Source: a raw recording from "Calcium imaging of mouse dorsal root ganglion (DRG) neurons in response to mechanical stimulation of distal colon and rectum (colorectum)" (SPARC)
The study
The authors keep DRGs connected to the colorectum ex vivo, stimulate the colorectum mechanically (distension, mucosal shear) and then chemically, and map responding neurons across thoracolumbar and lumbosacral ganglia.

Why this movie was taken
One of many routine recordings, not chosen for its content, so it may be uneventful. It shows the L2 ganglion of a male mouse (25.8 weeks, saline group). The file name indicates mucosal shear: fluid flow along the colorectal lining (20-30 ml/min in the record). VGLUT2 sensory neurons express GCaMP6f (brighter when calcium rises); only a small share of a ganglion's neurons serve the colon. Widefield. Top: fluorescence, reduced in size. Bottom: same field, aligned, showing each spot's rise over baseline relative to its surroundings (black none, white 4%), lightly smoothed in space and time; it hides field-wide changes, and focus shifts, movement or debris can light it up. Rings or crescents during shifts are probably dust. 175 frames, 0 to 34.8 s, one kept in 12 of 2100, so brief events can be missed. Stimulus times and scale are not recorded; the record's pixel size and frame rate do not fit this file.

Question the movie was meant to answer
Do any neurons in this ganglion change their calcium signal during mucosal shear, and if so, which ones and when?

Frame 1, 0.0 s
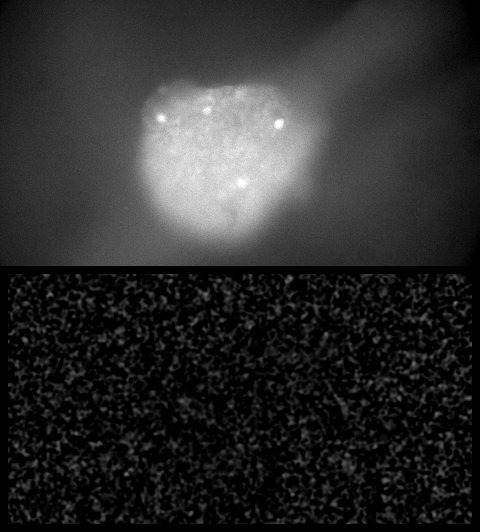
The L2 dorsal root ganglion holds the cell bodies of sensory neurons whose axons run in one direction to peripheral tissue and in the other to the spinal cord. Here it is a rounded, glowing mass, with a dimmer band continuing from it that is probably nerve or root. From other work, a minority of neurons at this level reach the colon through the splanchnic nerves. When their endings are deformed, mechanically gated channels such as Piezo2 can depolarise them and trigger spikes. Spikes that invade the soma open voltage-gated calcium channels, and GCaMP6f brightens within tens to hundreds of milliseconds, then decays over about 1 to 2 s in these somata [PMC6513768]. Flow along the mucosa tests whether any neurons here sense shear.

At this moment no neuron is clearly active. Small, crowded somata are resolvable mainly along one margin, while VGLUT2 neurons lying deeper merge into a diffuse glow. Four much brighter spots, probably somata, stand out. Most of their brightness is standing signal: perhaps strong GCaMP6f expression, or high resting calcium in stressed or injured cells. Two of them reach the top of the brightness display, so only the change map can show whether they vary. Three have no matching rise there; the deeper one coincides with a faint excess that the coarse noise of this first map cannot confirm. A faint streak along the ganglion's edge is more likely noise or slight movement than firing. Whether flow has begun is unknown.

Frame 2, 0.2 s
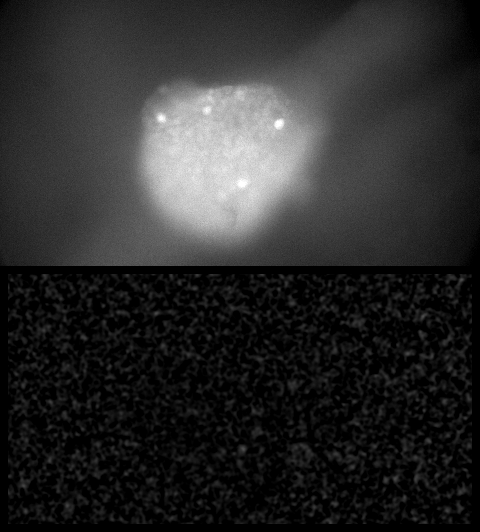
The ganglion shows one faint local signal and no group response. The four bright somata and the crowded small cells along the margin keep their places, and only the bright soma deeper in the ganglion, away from that margin, rises over baseline. Its excess is small, about 0.7%, but compact, centred on the cell and clearly above the surrounding flicker. A few spikes could let in enough calcium to cause this, although a single spike in a well-focused soma usually gives more than 3% in this kind of recording [PMC6513768]. A slight shift in focus or position, which changes the signal most where a bright cell meets a dimmer background, could do the same. Its time course should help separate these: a GCaMP6f transient should decay within a second or two.

A weaker, diffuse patch lies near the ganglion's edge and is too broad to assign to one neuron. The earlier edge streak has faded, which fits movement or noise. The calmer background probably reflects the map's smoothing in time, not quieter cells.

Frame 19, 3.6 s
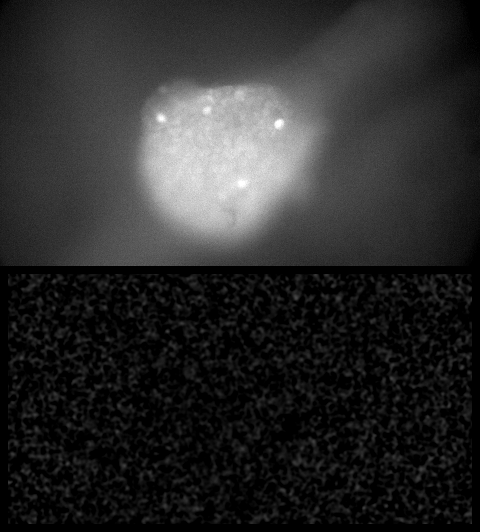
The ganglion's VGLUT2 neurons show no new response over these 3.4 s; three of the four bright cells and the marginal somata stay within the flicker. The deeper bright soma keeps its faint excess at about 0.7% until roughly 2.4 s, falls to about 0.4% by 3 s without vanishing, and begins to climb again by 3.6 s. A flat plateau of over 2 s followed by a partial dip is unlike one GCaMP6f transient, which would rise and then decay steadily. Low-rate firing, a slow fall in resting calcium, bleaching of a bright cell, or a small displacement could each produce a weak excess of this kind.

The broad patch near the ganglion's edge has weakened but still lies slightly above the surroundings. It lies over a blurred bulge of the ganglion's edge and fades slowly, so it is probably tissue or out-of-focus material rather than one neuron. A small dark speck, probably drifting debris, has appeared over the ganglion's flank by about 3.2 s. No shear response is visible yet, but without stimulus timing this may simply be baseline.

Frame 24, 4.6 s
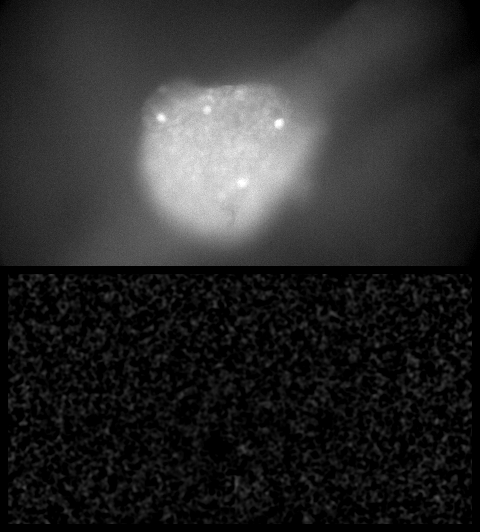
The ganglion as a whole is jolted at about 4.4 s, and flow has probably just started. It shifts very slightly, and within about half a second the surroundings dim by up to 4 to 5%, while the ganglion dims by less than 1%. A change strongest where there are no neurons cannot be a fall in their calcium; it is more likely optical, perhaps from fluid or tissue moving when a pump starts. Another shear recording of this same ganglion jolts and dims in the same way at 4.6 s, which makes a programmed stimulus likely, though no record confirms it.

The small somata along the margin and the other three bright cells stay at baseline. The deeper bright soma climbs back to about 0.8% around 4.0 s, before the jolt, so that rise is not a response to it. A dark patch, probably drifting debris, crosses from the ganglion's flank to beside this soma at the same time, lowering the surroundings against which its signal is measured. A weak streak appears along the nearby furrow with the jolt, as a slight tissue shift would cause. Sparse spiking remains possible, but a convincing response would need a larger rise confined to the soma, with neighbouring tissue still.

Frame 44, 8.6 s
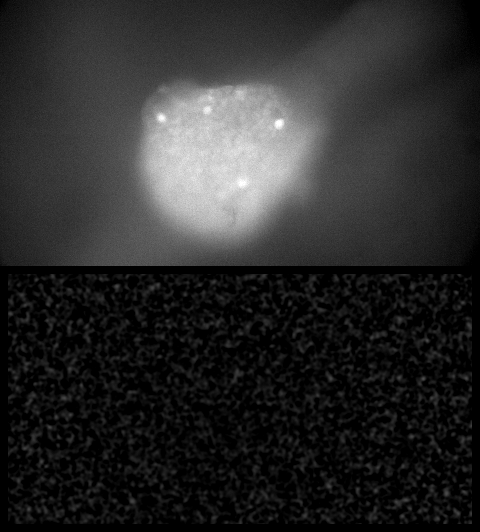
The ganglion gives no clear sign of a shear response over these 4 s, although flow has probably been on since the jolt at about 4.4 s. No VGLUT2 soma shows the fast, large rise expected of a burst. The deeper bright soma's faint excess comes and goes, reaching about 0.7% between 5.6 and 7.4 s, and is down to about 0.3% by 8.6 s, at the upper edge of the flicker. It did not grow after the jolt, as a shear-driven discharge should have made it do.

The streak along the nearby furrow lasts from the jolt until about 8.4 s, fading as the tissue slowly creeps back towards its earlier position. Movement therefore explains the furrow signal and probably contributes to the soma's.

The other three bright cells and the crowded somata along the margin stay within the flicker. If the jolt does mark flow, the neurons in view are either not colonic shear sensors or fire too little for the calcium entering their somata to be detected here.

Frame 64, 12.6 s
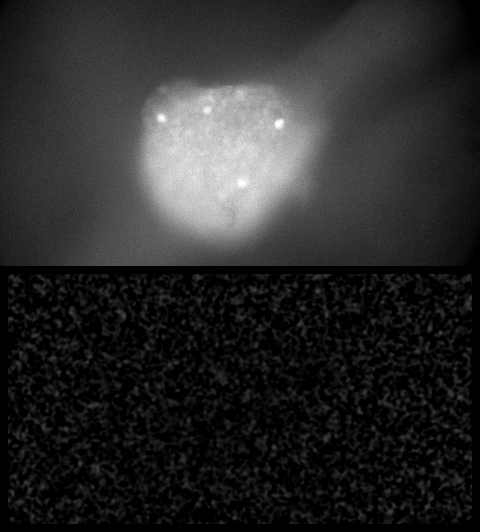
The ganglion shows no shear-like discharge from 8.6 to 12.6 s, and no VGLUT2 soma produces a large transient. The deeper bright soma keeps a weak excess, averaging about 0.3%, with brief peaks near 0.5% around 10 and 11 s, while the furrow beside it is now quiet. Because the two no longer vary together, movement of the furrow alone does not account for the soma's signal. A slow change confined to this cell, such as bleaching of a strong expresser or gradually falling resting calcium, would fit; so would slow drift in depth. Low-rate firing is possible but would need unusually small calcium transients.

The other three bright cells stay within the flicker, as expected if their glow comes from strong GCaMP6f expression or stable resting calcium rather than ongoing bursts. The flicker is weaker over the ganglion than over the dimmer surroundings, as expected where more light is collected, so a vigorous discharge in a well-focused neuron should have shown by now. Transients well below 3%, or firing in deeper cells blurred by overlying tissue, could still be missed.

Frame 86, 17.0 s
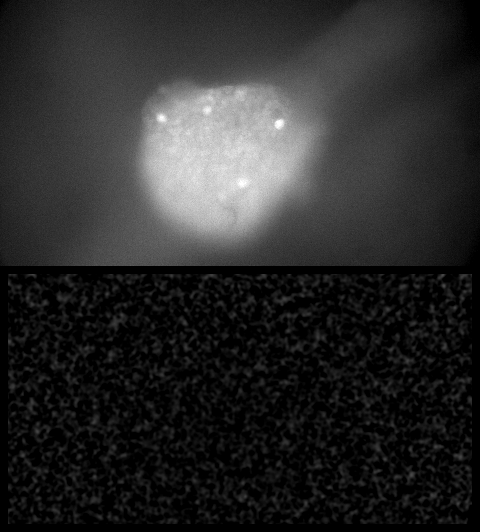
The ganglion stays free of large calcium transients from 12.6 to 17.0 s. The small VGLUT2 somata along the margin and three of the four bright cells show no rise that persists at one place. The deeper bright soma still averages about 0.3%, above the rest of the ganglion, with a brief peak near 0.5% at about 13.6 s. The excess is weaker than in the first seconds and has fallen while flow was probably on, so it behaves more like a slow trend than a response.

A modest rise in a well-focused soma should not be buried in the flicker here, which makes the silence informative. It also fits what is known of this pathway: mucosal afferents make up only about 4% of mechanosensitive fibres in the mouse splanchnic supply, and muscular-mucosal afferents, the other class sensitive to light mucosal contact, are absent from it [PMC6288476]. An L2 ganglion with no shear responders would therefore be unsurprising. Equally, the timing of flow is only inferred, so absence of a response is not yet proof of insensitivity.

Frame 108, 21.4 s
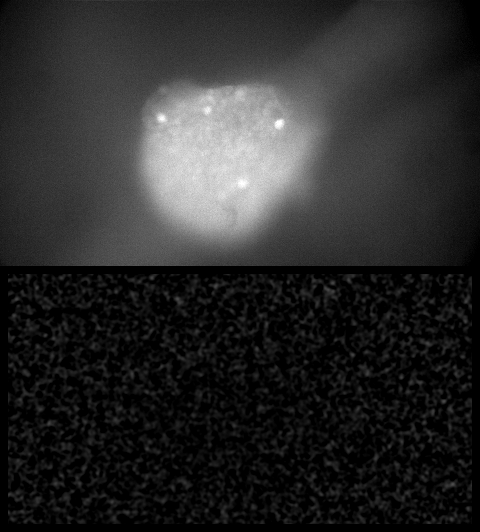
The ganglion remains without a recognisable transient from 17.0 to 21.4 s. Three of the four bright somata and the small cells along the margin stay within the flicker. The deeper bright soma continues its slow decline, averaging about 0.25%, with one brief peak near 0.5% around 18 s, too small and short to tell from flicker riding on that trend. The flicker is again weaker over the ganglion than around it, so a clear transient in a well-focused soma should have been visible.

The quiet also says something about spontaneous activity. In other work, most sensory somata in uninjured ganglia fire little or not at all without a stimulus; in L4 ganglia of saline-injected control mice, about 8% were classed as spontaneously active [PMC11017743]. Mucosal afferents in particular are usually silent at rest and answer contact with a brief burst [PMC6288476]. This saline-group ganglion fits that pattern. Steadily glowing cells are more likely strong expressers, or cells with chronically raised calcium, than neurons firing in distinct bursts. If flow is on, as the earlier jolt suggests, no well-focused neuron in view is following it strongly.

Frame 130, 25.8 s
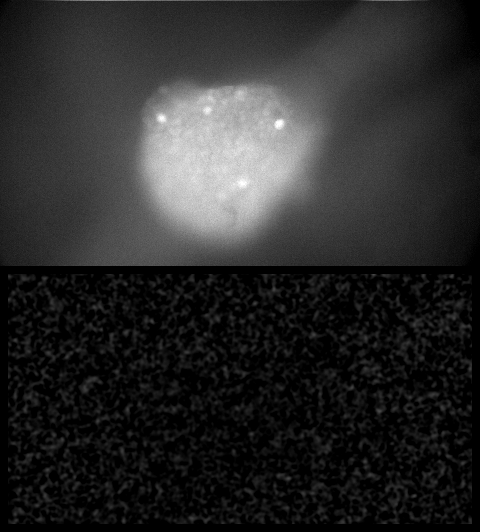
The ganglion stays silent from 21.4 to 25.8 s: no VGLUT2 soma shows a calcium rise that stands clear of the flicker at one place. The deeper bright soma has now sunk into the background, completing a decline spread over more than 20 s. A GCaMP6f transient recovers within a second or two, so bleaching, falling resting calcium or slow drift explains it better than one burst. Two of the bright cells nearer the margin lie marginally higher than before, by less than 0.1%; cells changing in opposite directions fit a slight drift or tilt better than shared firing.

The patch that looks slightly stronger at 25.8 s lies beside the ganglion, away from any resolvable soma, so it is not a neuron's response. A thin line at the field's border strengthens gradually, which suggests slow drift, while the small somata along the margin keep their sharpness. Breathing and heartbeat are absent ex vivo, but colonic contraction, bath flow or the perfusion itself could tug gently on the attached nerves. Faint slow trends at the bright somata should therefore be distrusted unless they outgrow the drift and decay like a GCaMP6f transient.

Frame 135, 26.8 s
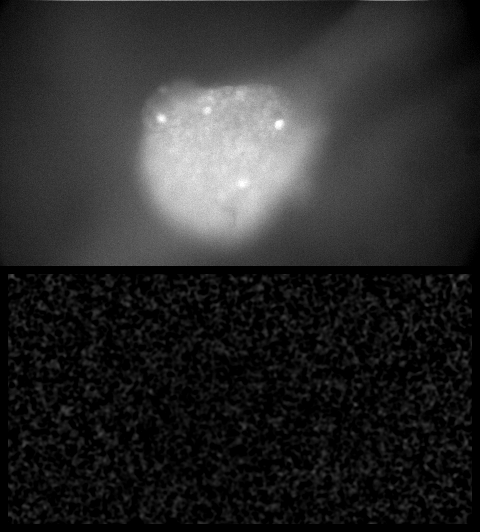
The whole field changes at 26.2 to 26.6 s, and flow has probably just stopped. The surroundings brighten by up to about 5%, the ganglion by only about 1%, and the tissue shifts very slightly: the reverse of the dimming at 4.4 s. Because the change is strongest where there are no neurons, it is not calcium entry. The other shear recording of this ganglion brightens in the same way at 26.6 s, so the two jolts probably bracket a flow of about 22 s, although the file does not state it.

No VGLUT2 neuron answers the jolt. The small cells along the margin and three of the four bright somata stay within the flicker, and the deeper bright soma drops below its baseline relative to its surroundings, as expected if extra haze dilutes its contrast. The stronger patch beside the ganglion fades within about half a second, as noise would. A vigorous burst in a well-focused soma should leave a GCaMP6f signal lasting several of these frames, so none probably occurred here. Weak or deep firing could still be missed.

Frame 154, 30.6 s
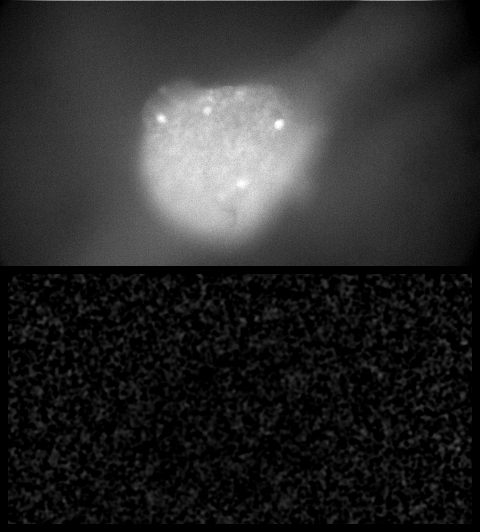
The ganglion stays silent from 26.8 to 30.6 s, the seconds after flow has probably stopped. No VGLUT2 soma, including the four bright cells, shows a rise that holds its place above the flicker, and the deeper bright soma stays below its earlier level. There is thus no sign of an after-discharge or of a response to the end of flow.

The surroundings keep the brighter level reached at 26.6 s. The small somata along the margin and the furrow keep the same sharpness within frame-to-frame scatter, so no focus change is evident. A faint patch between the deeper bright soma and the furrow is visible, but the change map shows no rise there; it is a dim cell or structure rather than a neuron that has just taken up calcium.

More than 30 s have now passed without a recognisable GCaMP6f transient. If flow ran from about 4.4 to 26.4 s, shear recruited no strongly firing, well-focused neuron here.

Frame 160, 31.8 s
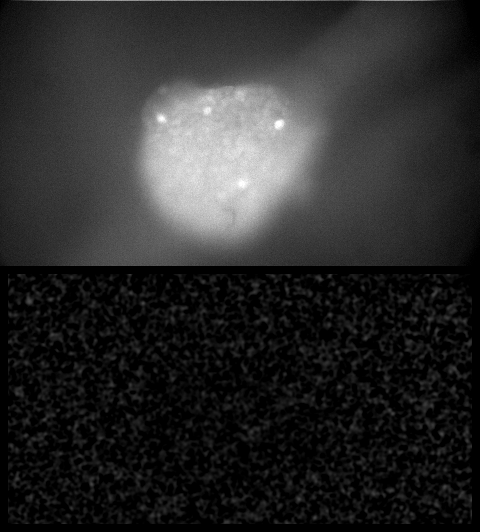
The ganglion stays silent from 30.6 to 31.8 s: no VGLUT2 soma, including the four bright cells and the small ones along the margin, shows a rise that outlasts the flicker, so no GCaMP6f transient is recognisable.

The tissue is also steady. The marginal somata and the furrow near the deeper bright soma keep their sharpness within the usual scatter, the field stays at the brighter level it reached at 26.6 s, and no new jolt appears. Silence in steady tissue is the more informative kind, because movement is neither hiding nor imitating a signal. If flow has ended, as that brightening suggests, it describes a resting ganglion: one whose neurons carry little spontaneous discharge into their somata.

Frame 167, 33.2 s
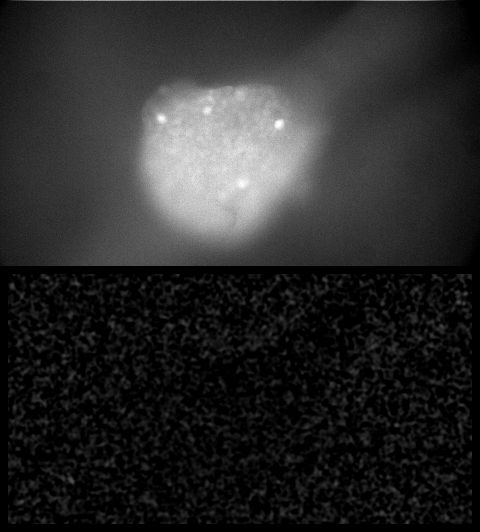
The ganglion's neurons stay silent from 31.8 to 33.2 s, although the whole field is disturbed. At about 32.4 to 32.8 s the surroundings and the band of probable nerve dim by about 3 to 5%, while the ganglion dims by only 1 to 2%. As at the earlier jolts, a change strongest outside the neurons is optical, perhaps from moving fluid or a new disturbance of the bath, and is not a fall in calcium.

By 33.2 s a broad dark shadow, probably an out-of-focus bubble or debris, lies over the nerve-like band beside the ganglion. This accounts for the faint unevenness there, which gives no evidence of axonal calcium. The four bright somata and the small cells along the margin show no rise that holds its place above the flicker; calcium entry from a burst of spikes should have left a compact GCaMP6f signal over one cell, and none appears. Nothing shows whether this disturbance marks another change in flow.

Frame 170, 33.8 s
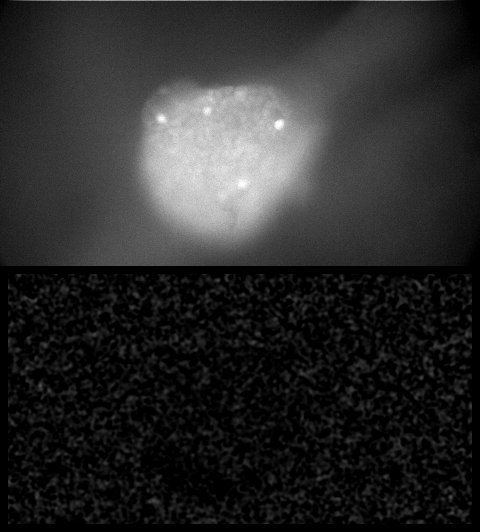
The ganglion's neurons stay silent from 33.2 to 33.8 s while a shadow passes over them. A broad dark area sweeps from the nerve side across the marginal somata at 33.4 s, over the middle of the ganglion at 33.6 s and towards the opposite edge by 33.8 s, dimming the tissue beneath by about 3 to 4%. It moves steadily across many cells within 0.6 s and covers surroundings as well as ganglion, so it is probably an out-of-focus bubble or debris drifting in the bath, not a wave of falling calcium.

A very faint, broad excess along the margin of small somata at 33.2 to 33.4 s borders this shadow. The change map measures each spot against its surroundings, so tissue beside a shadow can look brighter; the excess never resolves into separate cells and is gone by 33.8 s. No VGLUT2 soma, including the four bright cells, develops a compact calcium rise that holds its place. The band of probable nerve shows no signal of its own once the shadow has passed.

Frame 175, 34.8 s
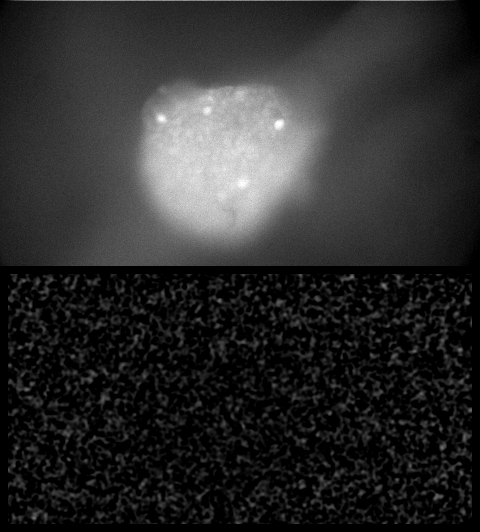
The ganglion ends the recording silent: from 33.8 to 34.8 s no VGLUT2 soma, including the four bright cells and the small ones along the margin, develops a compact rise that holds its place. The drifting shadow leaves the ganglion by about 34 s, and the surroundings recover only part of their brightness. The flicker strengthens at 34.8 s, but it does so across the empty surroundings as well as the ganglion, so it is not cells firing together; smoothing in time probably has fewer frames to average at the end of the movie.

Over the whole 34.8 s, then, no neuron in view shows a recognisable GCaMP6f transient. The only candidate, the deeper bright soma, began with an excess of about 0.7%, present before the jolt at 4.4 s, and lost it gradually by about 25 s. That course fits bleaching, slow drift or falling resting calcium better than a shear response. If flow ran between the jolts at about 4.4 and 26.4 s, it drove no strong discharge in a well-focused soma here, and even single spikes of the usual size, over 3% [PMC6513768], should have shown. Smaller transients and deeper cells could be missed, so the recording cannot show that L2 lacks shear-sensitive colonic neurons.

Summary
The L2 ganglion houses sensory neurons, a few of which, from other work, reach the colon. If shear opens mechanically gated channels in their endings, spikes travel to the soma, calcium enters, and GCaMP6f brightens quickly and decays over a second or two.

Here no neuron produced a recognisable transient. Four bright cells, probably somata, glowed throughout, while smaller somata stayed at baseline along one margin and deeper neurons blurred into a diffuse glow. The deeper bright soma alone showed a faint, compact excess: about 0.7% from 0.2 s, dipping near 3 s, peaking near 0.8% at 4.0 s, then declining unevenly to background by about 25 s. The field changed in steps. At about 4.4 s the tissue shifted slightly and the surroundings dimmed by up to 4 to 5%; at about 26.4 s this reversed. The ganglion itself changed by only about 1%, so the steps are not calcium signals. The field dimmed again at about 32.6 s, and a shadow, probably an out-of-focus bubble or debris, crossed the ganglion from 33.2 to 34.0 s. Stronger flicker at 34.8 s also covered empty surroundings, so it was not neuronal.

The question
I saw no neuron change its calcium signal convincingly, so I can name no shear responder and no response time. Flow timing is not recorded, but the paired steps at 4.4 and 26.4 s probably mark its start and end: another shear recording of this ganglion has the same pair at 4.6 and 26.6 s. On that reading the movie samples before, during and after flow, and the ganglion is silent in all three. An L6 ganglion from another mouse, recorded during the same kind of stimulus, shows compact rises of about 2 to 4% in several somata, most beginning within a second or so of a similar tissue jolt at 5.8 s, so responses of ordinary size would be visible here.

The deeper bright soma's excess is the only candidate, and a weak one: it preceded the first step, did not grow after it and faded over some 20 s. Transients well below 3%, and firing in deep or out-of-focus neurons, could be missed. A silent L2 ganglion is plausible, because mucosal afferents are about 4% of mechanosensitive fibres in the mouse splanchnic supply and muscular-mucosal ones are absent [PMC6288476].

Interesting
1. Four cells are far brighter than their neighbours yet produce no transient (all frames). They may express GCaMP6f strongly, or hold high resting calcium because of injury or stress; the cause is a guess. Ratiometric or lifetime calcium imaging, a viability dye and a final depolarisation with high potassium would separate these: an overloaded or dying cell should respond little.

2. The deeper bright soma loses a faint excess over about 25 s. Bleaching, slow drift or falling resting calcium are likelier than sparse spiking. Analysing all 2100 frames with drift correction, repeating the recording with tetrodotoxin, and adding a calcium-insensitive reference fluorophore would test this.

3. The steps at 4.4 and 26.4 s may record the pump through the optics and the tissue. That they mark flow is an inference. Logging pump timing and colonic pressure, with a recording in which the pump runs but bypasses the colon, would test it and fix the response window.

